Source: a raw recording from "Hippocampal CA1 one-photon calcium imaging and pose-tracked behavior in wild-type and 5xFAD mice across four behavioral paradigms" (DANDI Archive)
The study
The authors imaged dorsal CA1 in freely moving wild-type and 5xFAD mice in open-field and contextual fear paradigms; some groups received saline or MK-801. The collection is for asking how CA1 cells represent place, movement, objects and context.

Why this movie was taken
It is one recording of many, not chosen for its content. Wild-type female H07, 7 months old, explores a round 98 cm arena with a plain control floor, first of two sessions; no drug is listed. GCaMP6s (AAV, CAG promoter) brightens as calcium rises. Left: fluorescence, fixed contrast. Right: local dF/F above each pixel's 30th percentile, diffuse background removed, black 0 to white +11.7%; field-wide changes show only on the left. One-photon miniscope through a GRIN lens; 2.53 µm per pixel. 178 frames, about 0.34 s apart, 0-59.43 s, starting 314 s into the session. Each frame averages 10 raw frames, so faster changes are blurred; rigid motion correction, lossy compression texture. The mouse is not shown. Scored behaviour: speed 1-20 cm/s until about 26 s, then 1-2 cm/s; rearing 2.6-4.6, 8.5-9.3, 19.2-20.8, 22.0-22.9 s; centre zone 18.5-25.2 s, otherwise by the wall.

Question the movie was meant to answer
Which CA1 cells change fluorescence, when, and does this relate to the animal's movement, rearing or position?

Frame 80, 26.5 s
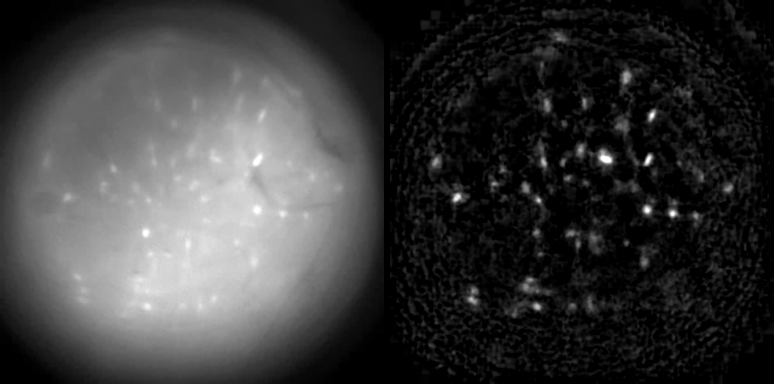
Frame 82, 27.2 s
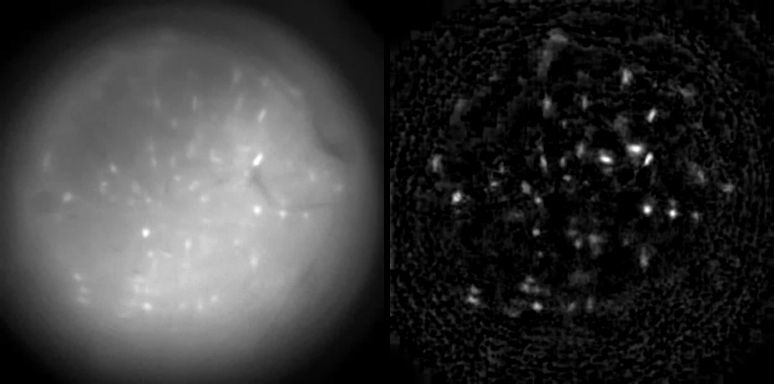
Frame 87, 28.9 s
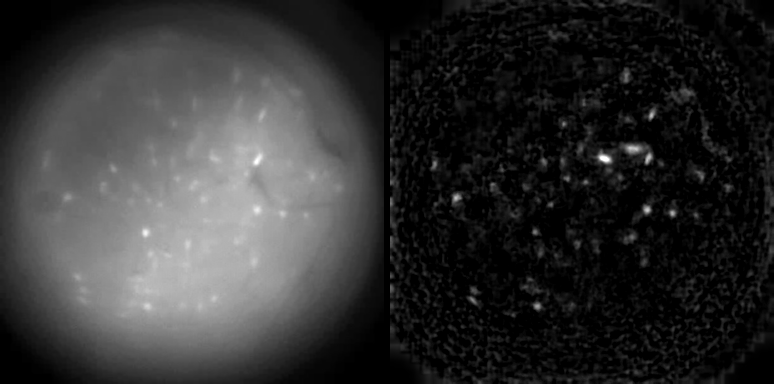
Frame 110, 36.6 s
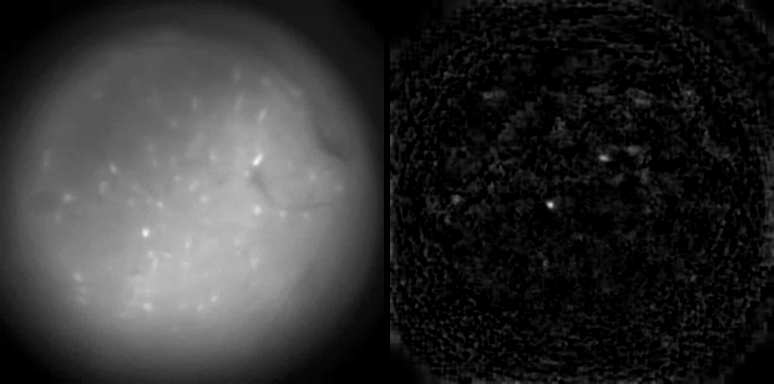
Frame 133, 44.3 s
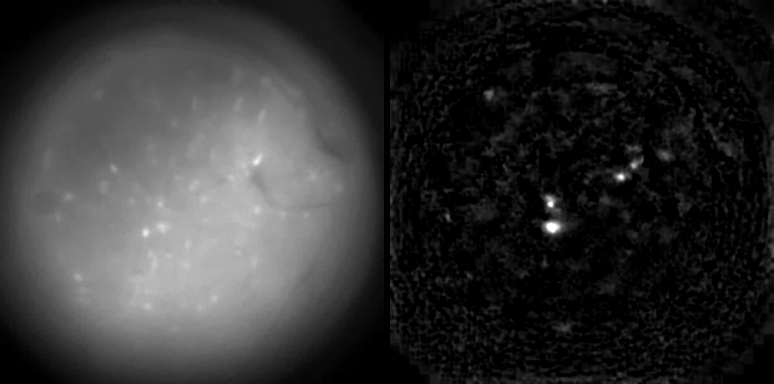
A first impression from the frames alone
The stop changes which CA1 cells are active, and the change outlasts the fall in field brightness. Seen: about thirty sources are raised during exploration. After the stop near 26 s the long-bright set sinks over about ten seconds, while raw field brightness levels off after about four. From about 38 s five to eight other sources are active, some at the display ceiling. The shorter near-stop at 6-8 s did not silence the long-bright set or visibly recruit the compact central cell or the fork chain, so low speed alone is not enough. Known: many CA1 cells and interneurons fire less in immobility. Inference: a slow state change, such as falling arousal or neuromodulator tone, may matter more than instantaneous speed. The baseline is each pixel's 30th percentile and more than half the clip is rest, so 'near baseline' means rest level, not silence.

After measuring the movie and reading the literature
Many hippocampal cells fade slowly after mice stop
When this mouse stopped exploring, 40 of 77 measured hippocampal spots that had been steadily bright faded over roughly ten seconds while 14 others became brightest, and the fading repeated in the same mouse a week later, but whether the slowness lies in the cells, the brain's state or the calcium sensor is untested.

First, what failed. I tried to explain the set by a leaky average of speed. It fits the whole clip, but one exponential at the stop fits as well, and before the stop the leak predicts the set moderately here (r 0.69 or 0.41 by measure) and not in the second session (0.11, -0.45). Nor does it help in H01 or H14. The mechanism is untested: there are no spikes, pupil or field potentials, and speed is known in 2 s means.

What is seen holds. On the raw panel, 40 of 77 spots chosen from the first 13 s stay at 0.71 of range until the stop and fall to 0.11 after 40 s. Field brightness drops with a constant near 1 s, the set with 5-7 s depending on fit. Fourteen of 77 spots peak in rest at over twice their earlier maximum, and population patterns before and after are anticorrelated (-0.47), though slow drift also produces some of that contrast.

In the same mouse a week later the decline repeats; 23 of 40 positions recur as movement spots, 12 expected. H04 shows the reverse order, 26 of 72 spots rising slowly after running begins; H13 is weak, H01 and H14 show no clear switch. So the slow decline rests on two stops in one mouse.

The first reader's step from 'the short stop did not silence them' to 'a state matters more than speed' is half right. Instantaneous speed does predict poorly (r 0.21 to -0.60 before the stops). But the short stop lasted about 2 s, and any slow process, including calcium clearance, would barely move in that time. A dip is present in 30 of 40 spots by difference and 18 of 40 by ratio, so it may be field brightness.

Could the preparation of the clip make it? Averaging ten frames blurs 0.34 s, far less than the tail. Rigid correction leaves under 0.02 px, vessel contrast is stable, and the percentile baseline was not used. Overlap with out-of-focus cells in one-photon images is not removed, and the one-minute excerpt confounds stillness with one wall position. Isolated transients decay in 2.5 s, but only four come from set spots, so the sensor may carry much of the tail; 21 of 38 spots are slower than nearly all transients.

Nearest opened work is PMC10808551: most CA1 PV and SOM interneurons rise with running and few fall. What remains new is the slow, recurring decline after a natural stop, in one mouse. Many stops of graded length, with position matched, would decide it.

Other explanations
1. Calcium/indicator clearance after tonic firing. For: 17 of 38 set ROIs decay within 5.3 s, inside the range of isolated transients; long firing may slow clearance. Against: 21 of 38 are slower than that. The comparison is weak, since only 4 transients come from set ROIs. Part of the tail 60%; all of it 35%.
2. Slow arousal or neuromodulator state (first reader's). For: instantaneous speed predicts poorly; short slowing changes the set less than the long stop; H04's 26 movement ROIs reach half level a median 11 s after running starts. Against: no state measure; the short stop lasted about 2 s, so its small effect is also what slow clearance predicts. 35%.
3. Speed-history integration. For: full-clip fits. Against: the pre-stop tests above, especially session 2. 30%, overlapping with 1 and 2.
4. Place or context. The mouse stays by one wall after 26 s, so rest cells may code that spot. 3 of 14 rest positions match a week later (0.6 expected, p=0.015); 7 of 7 session-2 rest positions are brighter at rest here, but in the reverse test 57% have the wrong sign. Sitting positions are not given. Possible for the rest set (40%), unlikely for the 40-ROI set.
5. Chance coding of time or slow drift. Splits elsewhere in the clip also give contrast (median 0.48 against 0.61 at the stop), so the correlation blocks alone are weak evidence; the held-out decline at the stop is stronger. 10%.
6. Field brightness, focus, motion, display baseline or bleaching. Under 5% for the long decline; the 6-8 s dip may be this (pre-stop difference trace correlates 0.81 with field brightness).

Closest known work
Nearest opened: PMC10808551 (passages). Two-photon imaging of CA1 interneurons: 63.7% of PV and 56.6% of SOM cells rise with running speed, 3.9% and 5.3% fall; cites Arriaga & Han 2017 on locomotion and immobility inhibitory networks. Same: a large movement-on and small movement-off set. Differs: identified interneurons, head-fixed, no decay after a stop in the passages read.

PMC13400744 (opened, passages): CA1 units in immobility; arousal fluctuations gate a subset of place cells. Same: internal state beyond speed changes which cells fire. Differs: head-fixed electrophysiology, states within immobility.

PMC6428725 (opened, passages): state-dependent calcium in 9 CA1 oriens interneurons, locomotion against immobility.

PMC8775446 (opened, passages): free-exploration CA1 imaging; place cells, not rest.

Kay et al. 2016 PMC5037107 (not available) and Arriaga & Han 2017 (not opened): leads only.

Left as new: the several-second decline of a set recurring over a week after a natural stop in a freely moving mouse, in one mouse.

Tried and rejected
Leaky average of speed as the explanation: fits the whole clip, not better than one exponential at the stop, and fails before the stop in session 2.
Spot/background ratio alone: in some ROIs, including very bright ones near display white, it runs opposite to field brightness (r down to -0.83), so both measures are reported.
Early-minus-late selection is circular; replaced by first-half selection and other-session positions.
Leak rise time: not identifiable in session 2 or H04.
Rest-set anticorrelation: 10% of ROIs below -0.5, null mean 20%, not significant.
Transient decay in session 2: fits hit the 30 s bound in 7 of 18 set cases, unusable.
Guessed ids for Arriaga & Han were not in the collection.

